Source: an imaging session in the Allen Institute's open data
# Familiar pictures first excite VIP interneurons, then suppress them

In the visual cortex of a trained mouse, VIP interneurons are known to work in two ways. New pictures excite them. Familiar pictures suppress them, and they fire instead in the gaps between pictures, most of all when an expected picture fails to appear. The two patterns are usually described as properties of different sets of pictures, shown in different sessions.

In this session the same cells showed both patterns with the same pictures. The mouse had seen these pictures in 13 earlier sessions, yet for the first few minutes its VIP cells responded as if they were new. The familiar pattern took about ten minutes to take over, and it strengthened for much of the hour. When the pictures finally stopped, the cells became more active than in any minute of the task. The mouse hardly performed the task, but at first it braked when the picture changed, and that reaction faded over the same ten minutes. The reversal may therefore reflect habituation in the cortex, fading attention, or both.

## The cells and the experiment

VIP cells are inhibitory neurons named after the vasoactive intestinal peptide they make. A main target is another inhibitory class, the somatostatin cells, which in turn inhibit the excitatory pyramidal cells. Active VIP cells can therefore release the cortex from inhibition. Somatostatin cells also inhibit VIP cells, and this mutual antagonism is thought to regulate cortical gain (Millman and colleagues, eLife, 2020). The two response patterns for new and familiar pictures were described by Garrett and colleagues (eLife, 2020).

The Allen Institute imaged 24 VIP cells in layer 2/3 of primary visual cortex, 175 micrometres deep, in a five-month-old female mouse. The cells carried the calcium indicator GCaMP6f. Activity is given here as a percentage of resting fluorescence (ΔF/F), averaged over the cells unless stated otherwise. A "response" is a change in that quantity. Faint stray light from the screen confirmed that pictures and recording were aligned to within one imaging frame, 32 milliseconds.

For an hour, one of eight natural pictures flashed for a quarter of a second, with half a second of grey between flashes. Every so often the picture changed, and licking then earned water. On 207 occasions a flash was omitted. These were the first omissions the mouse had ever encountered. Five minutes of grey screen came before and after the task, and a short film ended the session.

The mouse received five free drops of water in the first 65 seconds. It then missed 300 changes in a row, and caught only 5 of 335 overall, all in the last eight minutes. It was awake and busy, however: it ran for 89% of the hour and covered about 670 metres. This gives an unusually long view of the circuit with steady locomotion and almost no licking or reward.

## 1. The response to a flash reverses within ten minutes

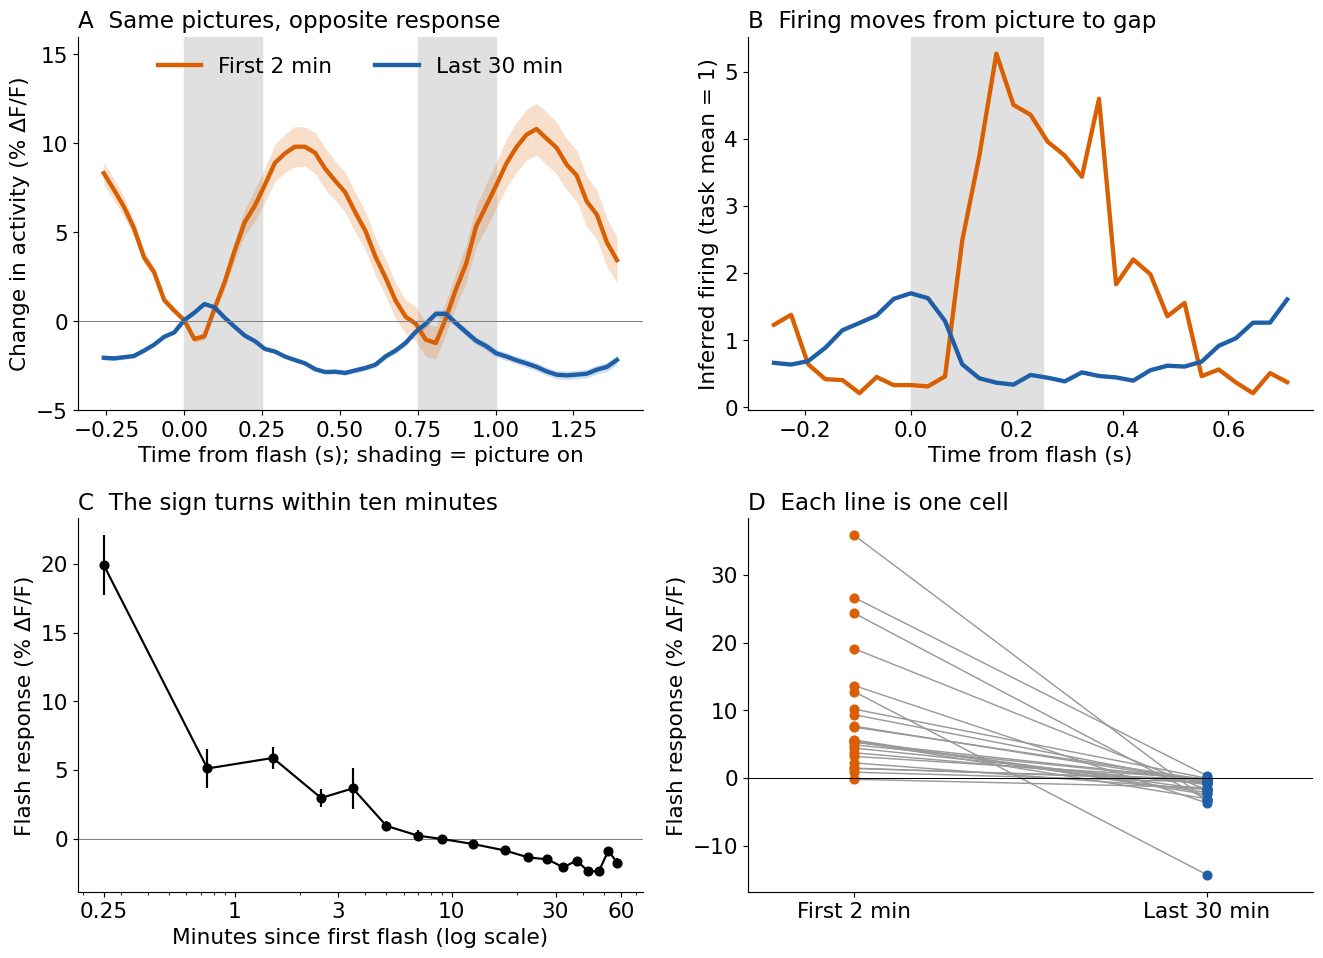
In the first 30 seconds, a repeated flash raised activity by 20% on average. Over the first two minutes the average was 9.0%, and 20 of the 24 cells were significantly excited. The response then faded, passed through zero between about the seventh and tenth minutes, and turned negative. In the last half hour it was −1.8%. By then 19 cells were significantly suppressed and none was excited. Sixteen cells were significant in both directions, so individual cells changed sign.

Firing inferred from the calcium signal shows the change more sharply. Early on, it rose more than tenfold, starting about 100 milliseconds after the picture appeared. Late in the session, it climbed through the grey gap and peaked as the picture arrived. It then dropped to about a quarter of that peak, with much the same delay. Large positive responses still occurred, but after fewer than 1% of late flashes.

The reversal held for all seven pictures that appeared in the first two minutes. Speed and pupil size do not explain it: late flashes matched to early ones for speed (23 cm/s) and pupil size gave −2.0%. Nor does the free water, since the first ten flashes came before any reward and gave +23%. The reversal also survived full subtraction of the glow from surrounding tissue.

Attention is harder to exclude. In the first two minutes the mouse braked by 11 cm/s when the picture changed, and it went on braking after the free water ended. The braking shrank to 5 cm/s in minutes 2–4 and 1 cm/s in minutes 7–10, in step with the cells' excitation. The early pattern did not return, however, when the mouse caught a few changes near the end.

One possible mechanism is that each flash delivers both excitation and inhibition to VIP cells, and that repetition or waning attention shifts the balance towards inhibition. Somatostatin cells are a candidate source. In other work they became more active as a grating grew familiar over days, and the cortical signatures of familiarity took several seconds of stimulation to appear (Hayden and colleagues, Journal of Neuroscience, 2021). The shift here took minutes, and no somatostatin cells were recorded, so this remains a hypothesis.

## 2. The first omissions produce no ramp

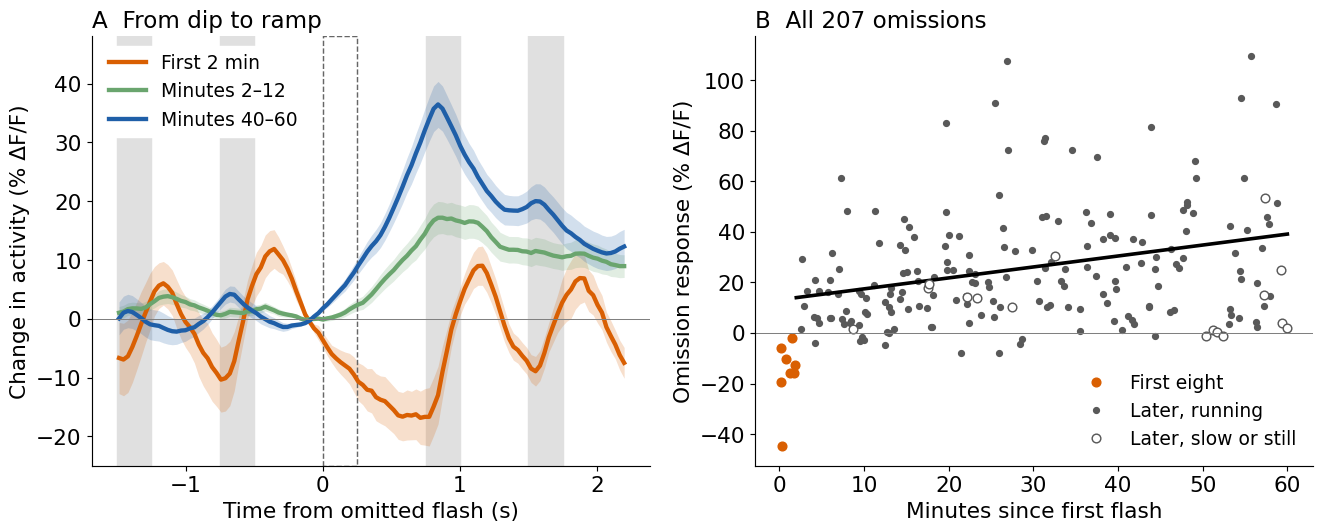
Averaged over the hour, omissions gave the standard result. In 22 of 24 cells, activity ramped upward through the lengthened gap. The population peaked 0.84 seconds after the missing flash was due, about 90 milliseconds into the next real picture. The ramp was widespread but uneven, with five bright cells supplying 74% of the summed signal.

The average hides a history. Each of the first eight omissions, all within the first two minutes, was followed by a fall in activity, of 16% on average (10% without the three that directly followed a change of picture). The cells were being driven by flashes, and without a flash their calcium simply decayed. After that, 172 of the 183 omissions that occurred during running were followed by a rise. The high starting level of the early trials is unlikely to be the reason for their fall, because 33 of 39 later omissions that started high still produced a rise.

The ramp then more than doubled, from 15% in minutes 2–12 to 32% in minutes 40–60. It was larger late than early in 21 cells. Single omissions varied widely, and the rank correlation with time was only 0.32. But the growth, about 4 percentage points every ten minutes, remained after allowing for speed, pupil, gaze, picture and starting level.

This is the opposite of what a simple surprise signal should do. The first omission of the animal's life ought to be the most surprising, and the two-hundredth much less so. The ramp also ignored recent omissions. It was 25% when the previous one lay less than 5 seconds back, and 25% when it lay more than 20 seconds back.

The simpler reading is that the ramp is a recovery from the last picture. Late in the session the cells were already climbing before a flash was due, and an omission let the climb continue. Electrical recordings in this task led Nitzan and Buzsáki (Science Advances, 2025) to a similar view of omission responses in visual cortex. An expectation of the flash rhythm that strengthens over the hour would also fit, however. With only one rhythm tested, this session cannot separate the two.

## 3. Each picture sets a level that lasts through the gaps

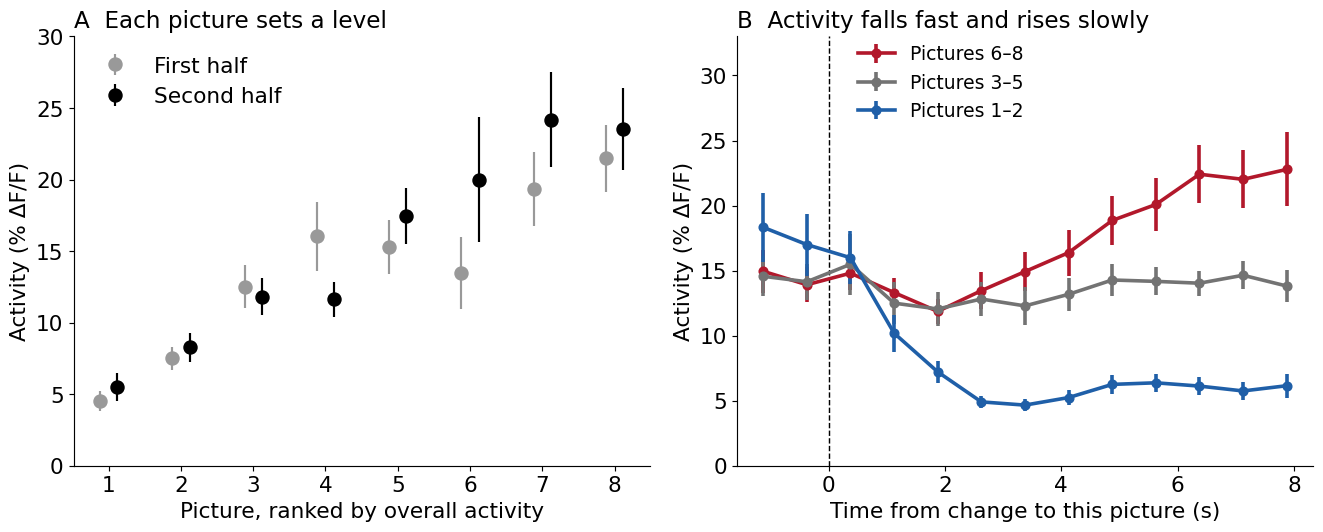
Although the pictures had largely stopped exciting the cells, their identity mattered a great deal. Once a picture had been shown four times, the population's average level was characteristic of it. That level ranged from 5% for the most suppressive picture to 23% for the most permissive (4% to 16% without the most active cell). Picture identity significantly affected 23 of the 24 cells. Behaviour hardly differed between pictures: mean speed lay between 20 and 22 cm/s, and pupil width varied by less than 3%.

The cells mostly agreed with one another. Seventeen were least active with the same picture. The population's profile across the eight pictures was nearly the same in the two halves of the session (correlation 0.88). The median cell's profile was also stable, at 0.76, against about zero with shuffled pictures. Fine preferences were less secure, as only eight cells kept the same top picture.

The differences persisted while the screen was blank. Activity in the grey gaps, averaged over a run of repeats, identified the picture 51% of the time in a half of the session not used for training. Chance was 12.5%, and running, pupil and gaze together managed 17%. The population average alone gave 27%, so the differences between cells carry information too. This need not be a memory of the picture, because calcium signals outlast firing.

Perhaps each picture recruits a different amount of inhibition, shared by the VIP cells in this patch. VIP cells are known to favour weak stimuli and to be suppressed by high contrast (Millman and colleagues, 2020). The local contrast of each picture is therefore a plausible cause, but the pictures were not available to test this. Even the most suppressive picture did not prevent an omission ramp, which reached 30% after it, compared with 21% to 41% after the others.

## 4. A change of picture lowers activity, and recovery is slow

The nine changes in the first two minutes briefly excited the cells, by 24%, but on average left them no more active a second or two later. That brief excitation faded, as it did for repeats, and the main effect of a change was then a fall. Across 170 later changes during running, with no lick or omission nearby, activity fell from 15.0% to 11.6% within about two seconds. All 24 cells moved downward, 18 of them significantly. There was no fall at 24 sham changes, where the picture stayed the same (18.0% to 17.8%).

The effect depended on the preceding picture. A switch to a more suppressive picture took activity promptly from 19.5% to 13.1%. A switch to a more permissive one gave no matching rise in the same interval (10.6% to 10.1%). As the right panel above shows, the two most suppressive pictures brought the cells to their floor in about three seconds. The three most permissive needed about six seconds, or eight to nine flashes, to lift them from a low of 12% to 22%. From the fifth flash onward, the current picture explained 29% of the variation in level and the previous picture only 2%.

Braking did not cause the fall. After the tenth minute the mouse slowed no more reliably at changes than at repeats, and the fall also occurred on trials without slowing (14.2% to 11.7%).

A plausible mechanism is that a different picture activates fresh, unadapted pyramidal cells, which recruit strong inhibition onto VIP cells. As that pathway adapts over several flashes, the VIP cells escape. If so, repetition works in opposite directions on two timescales. Over seconds, repeating one picture can free the VIP cells, whereas over minutes the whole stream of flashes comes to suppress them.

## 5. Running raises activity, but speed hardly matters

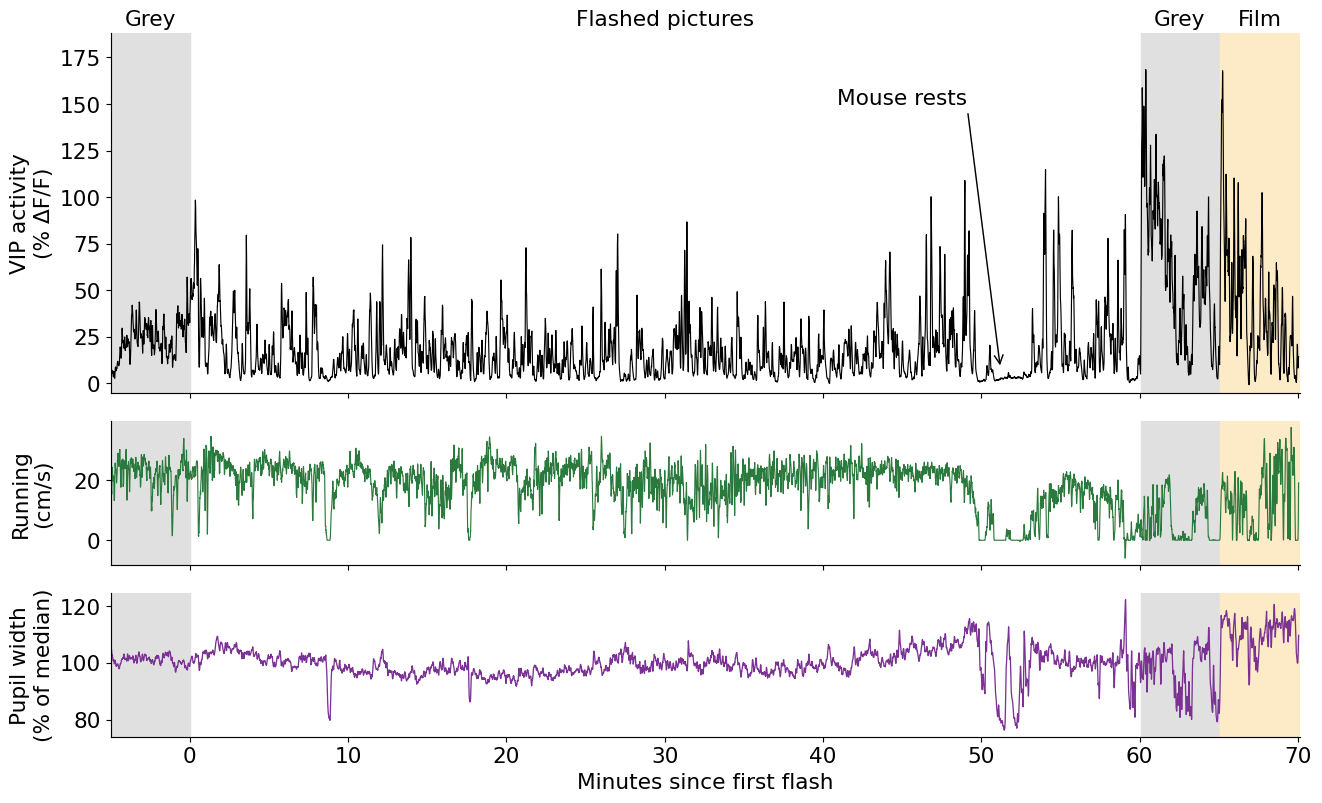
VIP cells are well known to be more active during locomotion (Pakan and colleagues, eLife, 2016). Here, during the flashes, activity averaged 17% while the mouse ran and 5% while it stood still, and 23 cells shared the difference. Most of the stillness came late, often with a constricted pupil; stillness with a normal pupil gave 9%. The rest around minute 50 appears in the figure as an almost flat stretch.

Once the mouse was running, however, speed hardly mattered (correlation −0.06), and neither did pupil size (0.08). The large swings in activity during the first 50 minutes took place against a nearly constant behavioural background. Rapid eye movements, 537 of them during running, came with a rise of only about 1%. Omission ramps were similar with and without an eye movement (28% and 25%), and omissions were not followed by lasting pupil dilation.

Only six omissions occurred with the mouse completely still. Four came when the pupil was below 85% of its usual width, and these produced almost nothing, between −1% and +4%. The other two came with a somewhat wider pupil, about three seconds after the mouse had stopped, and produced ramps of 19% and 53%. So the ramp can occur without ongoing locomotion. It may need the aroused state that accompanies running, though a wide pupil was not enough: three omissions during slow movement with a wide pupil gave no ramp. A neuromodulatory input such as acetylcholine could supply that background drive, with the pictures determining how much of it is expressed.

## 6. When the pictures stop, the cells rebound for minutes

The cells were far more active just after the task, with only grey on the screen, than in any minute of it. In the final minute of flashes, with the mouse mostly still, activity averaged 10%; running in the last ten minutes gave 24%. About two seconds after the last flash it passed 100%, and it averaged 107% over the next minute. Every cell increased. No minute of the task had exceeded 47%.

This was more than a return to the normal level for a grey screen. With the mouse running, the grey period before the task gave 24%, and the same grey afterwards gave 75%. Of the 24 cells, 23 were more active afterwards, although the mouse was running more slowly (14 against 23 cm/s) and its pupil was only 3% wider. Slow drift in the recording could account for part of that difference, but not for a step that took two seconds.

The rebound did not need sustained running. The mouse ran for only about half of the first minute, and activity stayed near 100% through its pauses, though none lasted five seconds. In the last two minutes of grey, activity was 56% during running and 18% at rest.

The rebound began like an omission ramp that no picture arrived to interrupt. One guess is that an hour of repeated suppression is offset by a slow rise in the excitability of VIP cells, or in their background drive. Each gap would then reveal a little of that rise, and the end of the task would reveal all of it. This would account for both the growing ramps and the rebound. But the task ended only once, and a response to the change of situation is also possible.

## 7. A film excites the cells at first, then activity falls over five minutes

The closing 30-second film was shown ten times. Twenty cells followed its time course reproducibly across showings, and the population was still following it in the last three. Overall activity, however, fell from 98% on the first showing to 14% on the last, and it fell in all 24 cells. The two showings had nearly the same mean running speed (16 and 15 cm/s) and pupil width (114% and 111% of the session median).

Visual input could evidently still excite the cells. Activity jumped from 5% to 44% in the film's first second, before the resting mouse began to run. But the film also roused the animal, whose pupil had been at 85%, so the first showing mixes vision with arousal. During running, the next three showings gave about 60%, no more than the preceding grey screen, and the last ones gave much less. The same habituating mechanism may be at work for film and flashes. The film followed the rebound, though, so part of its decline could be the rebound fading.

## What this suggests about the circuit

The session shows VIP activity depending on history at several scales: the fraction of a second since the last flash, the seconds since the last change, and the minutes since stimulation began. After the opening minute, almost none of it coincided with reward or correct performance. If these cells disinhibit the cortex as other work suggests, they would raise its gain at the start of a stream of input, when this mouse was also most reactive to it. They would withdraw that support as the stream continued, and restore it strongly whenever the input paused.

These are 24 cells in one mouse on one day. Several outlines are dim and may be dendrites, and one pair was so similar that it may belong to a single neuron. The opening minutes occurred only once, and this was the mouse's first session of this type, so something about the setting may have been new to it. Whether the reversal recurs every day, or happens at all in a mouse that keeps working for water, cannot be told from one session. What this session does show is that 13 sessions of experience were not enough to make the familiar pattern appear at the first flash.

